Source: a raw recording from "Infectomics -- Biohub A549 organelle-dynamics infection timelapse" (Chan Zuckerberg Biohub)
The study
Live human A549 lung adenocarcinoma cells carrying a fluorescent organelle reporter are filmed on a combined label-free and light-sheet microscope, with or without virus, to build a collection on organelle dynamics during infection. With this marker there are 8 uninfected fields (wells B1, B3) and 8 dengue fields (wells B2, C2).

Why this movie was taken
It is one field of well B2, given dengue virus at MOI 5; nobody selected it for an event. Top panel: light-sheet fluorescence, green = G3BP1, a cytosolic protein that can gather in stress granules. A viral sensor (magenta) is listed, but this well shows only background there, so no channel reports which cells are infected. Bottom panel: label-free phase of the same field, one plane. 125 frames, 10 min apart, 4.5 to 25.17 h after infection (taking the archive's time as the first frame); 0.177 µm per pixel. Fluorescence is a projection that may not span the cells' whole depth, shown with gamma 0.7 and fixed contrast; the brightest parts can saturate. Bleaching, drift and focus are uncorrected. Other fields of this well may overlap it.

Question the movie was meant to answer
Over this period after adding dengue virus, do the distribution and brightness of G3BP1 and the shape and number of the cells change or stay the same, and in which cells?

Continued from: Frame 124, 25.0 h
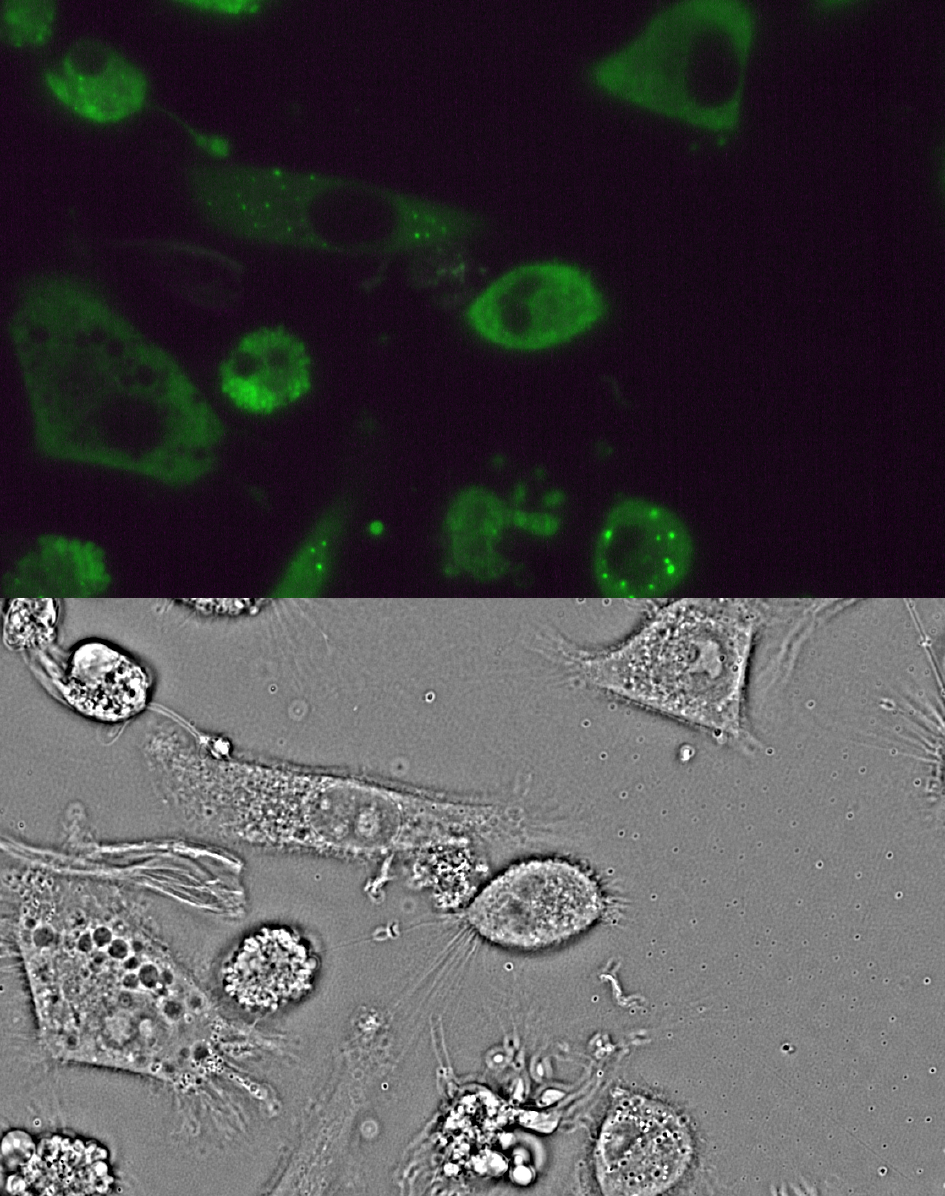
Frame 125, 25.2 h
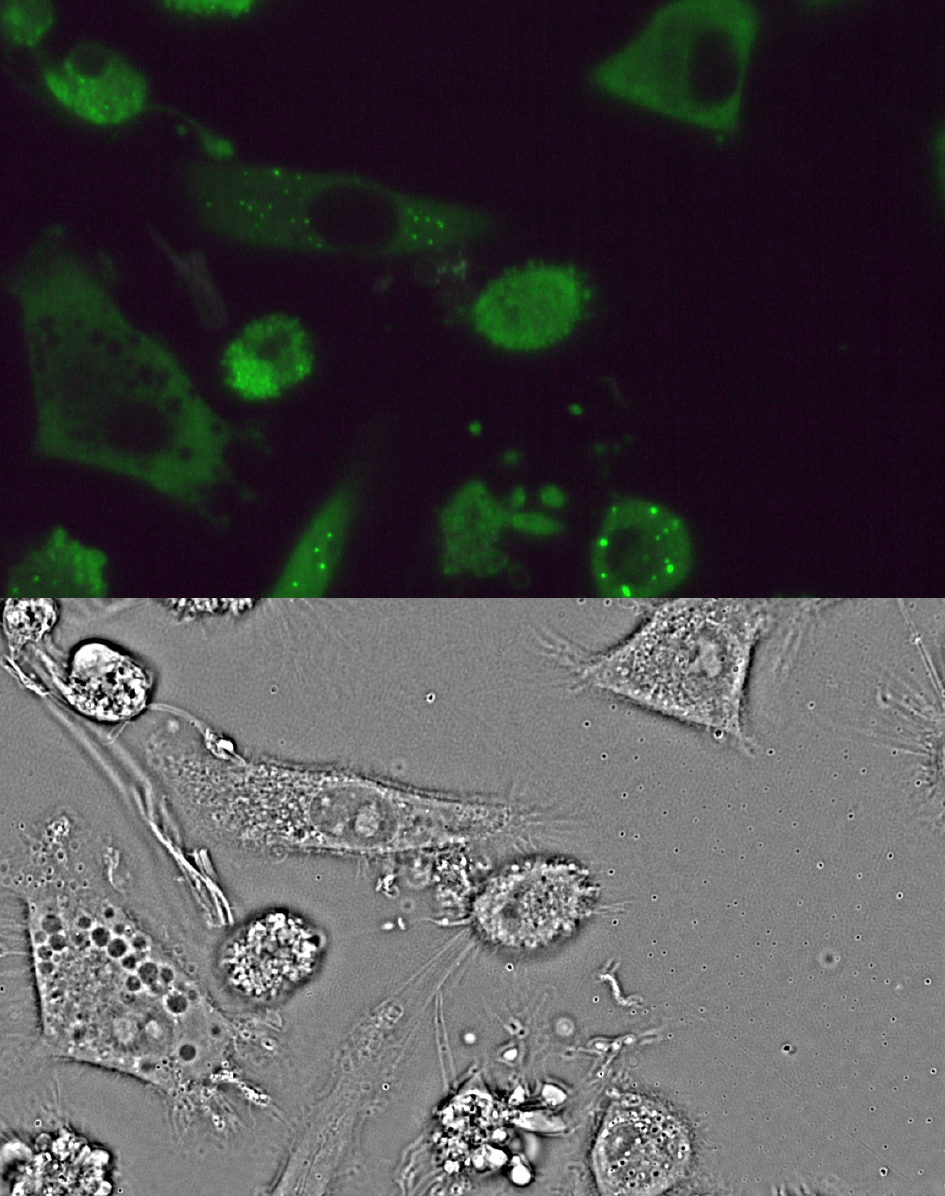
The right younger sister is either starting to die or entering mitosis. It shortens further onto its retraction fibres, and within 10 min G3BP1 fills most of the nuclear area it was excluded from at 25.0 h, while small protrusions roughen its whole margin in phase. The upper older sister's nucleus stays dark, so a field-wide focus shift is unlikely. Envelope breakdown as in the earlier mitoses would explain this, but no chromosome band is visible and the margin is rougher than in those smooth, rounding cells. Early apoptotic blebbing, or cytosol overlying the nucleus as the cell thickens, would also fit.

The collapsed left younger sister and the fragmenting lower older sister show no recovery. The upper older sister, the round post-mitotic cell and the spread cell at the lower edge keep their granules; the leftmost cell keeps its vacuoles and fills an upper process with diffuse G3BP1.

Over the movie, G3BP1 condensed in some cells, often reversibly, sometimes twice and at different times, while some neighbours divided and others collapsed late. Cell-by-cell PKR sensing of dengue RNA is plausible, but infection remains unmarked.

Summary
G3BP1 stays dispersed in the cytosol until translation stalls and released mRNA lets it condense into stress granules; restarting translation normally dissolves them. Early on, most of these A549 cells look unstressed, and two divide normally (5.2–6.5 h). From 9.0 h, single cells assemble granules at different times: the upper-left cell first, then the upper right edge cell (10.8 h), the younger sisters (about 11.7 and 12.5 h), the lower older sister (14.3 h), the spindle-shaped cell (16.3 h) and the upper older sister (18.8 h). Onset takes about 10–20 min, and early episodes reverse within about one to four hours as the cytosol refills. Some cells respond again: the upper-left cell at 14.5 h, the left younger sister at 22.0 h and, after a lull, the upper older sister by 22.3 h. The edge cell divides at 20.8 h. Three cells collapse into blebbed bodies, each within 10 min: the upper-left cell (18.5 h), the lower older sister (22.0 h) and the left younger sister (23.2 h), probably by apoptosis. The leftmost cell fills with vacuoles. PKR sensing of dengue RNA is a plausible trigger: in other work, dengue-infected A549 cells phosphorylate eIF2α through PKR after 12 h, peaking at 24 h [PMC10653888]. Infection is unmarked here.

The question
The movie answers partly. G3BP1 distribution changes in most cells that stay in view, at different times and often reversibly: it is largely smooth at 4.5 and 8.0 h, punctate in the right younger sister and the edge cell at 11.8 h, in the upper-left and spindle-shaped cells at 16.8 h, and in the upper older sister and round post-mitotic cell at 25.2 h. The leftmost cell shows only sparse early puncta. Spread cells look dimmer late, but cells in two uninfected fields dim too, so this is not evidence of infection. Shape changes clearly, with several rounded or fragmenting cells by 25.2 h. Divisions add cells and collapse probably removes some, but edge traffic prevents a net count. In the two fields checked from uninfected well B1, no comparable bursts of cytoplasmic foci appear, although blebbing cells, small vacuoles and divisions do; another field of this well and one of dengue well C2 both gain foci, mostly from about 14 h. This favours dengue as the granules' cause, but few wells were compared and no single cell here can be called infected.

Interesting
1. The younger sisters began granule assembly about 50 min apart, yet their episodes lasted about one and more than three hours, and the slower one later responded again and collapsed. Inherited viral RNA or PKR levels might set onset, with recovery controlled separately. The timing is clear; inheritance is a guess. Tracking many sister pairs against unrelated pairs, then staining double-stranded RNA and phospho-eIF2α, would test it.

2. The upper right edge cell dissolved its granules by 12.2 h and divided at 20.8 h; the spindle-shaped cell lost its own by about 18.5 h and was still spread at the end. Three other cells collapsed after one or two episodes, one of them with its foci still bright. Recovery may therefore mark tolerable stress, and repetition or persistence danger. The tracking is firm, the rule is a guess from few cells. A caspase reporter with PKR inhibition would test it.

3. The leftmost cell accumulated G3BP1-excluding vacuoles of 2–3 µm from about 17.2 h without clear granules. Some followed ringed ruffles at its margin, which favours macropinocytosis over endosomal swelling. The vacuoles are certain, their origin is likely but not proven, and a few small vacuoles also occur in uninfected cells. Fluorescent dextran, Rab5/LAMP1 markers, PIKfyve activity assays and viral antigen staining would distinguish these and link them to infection.

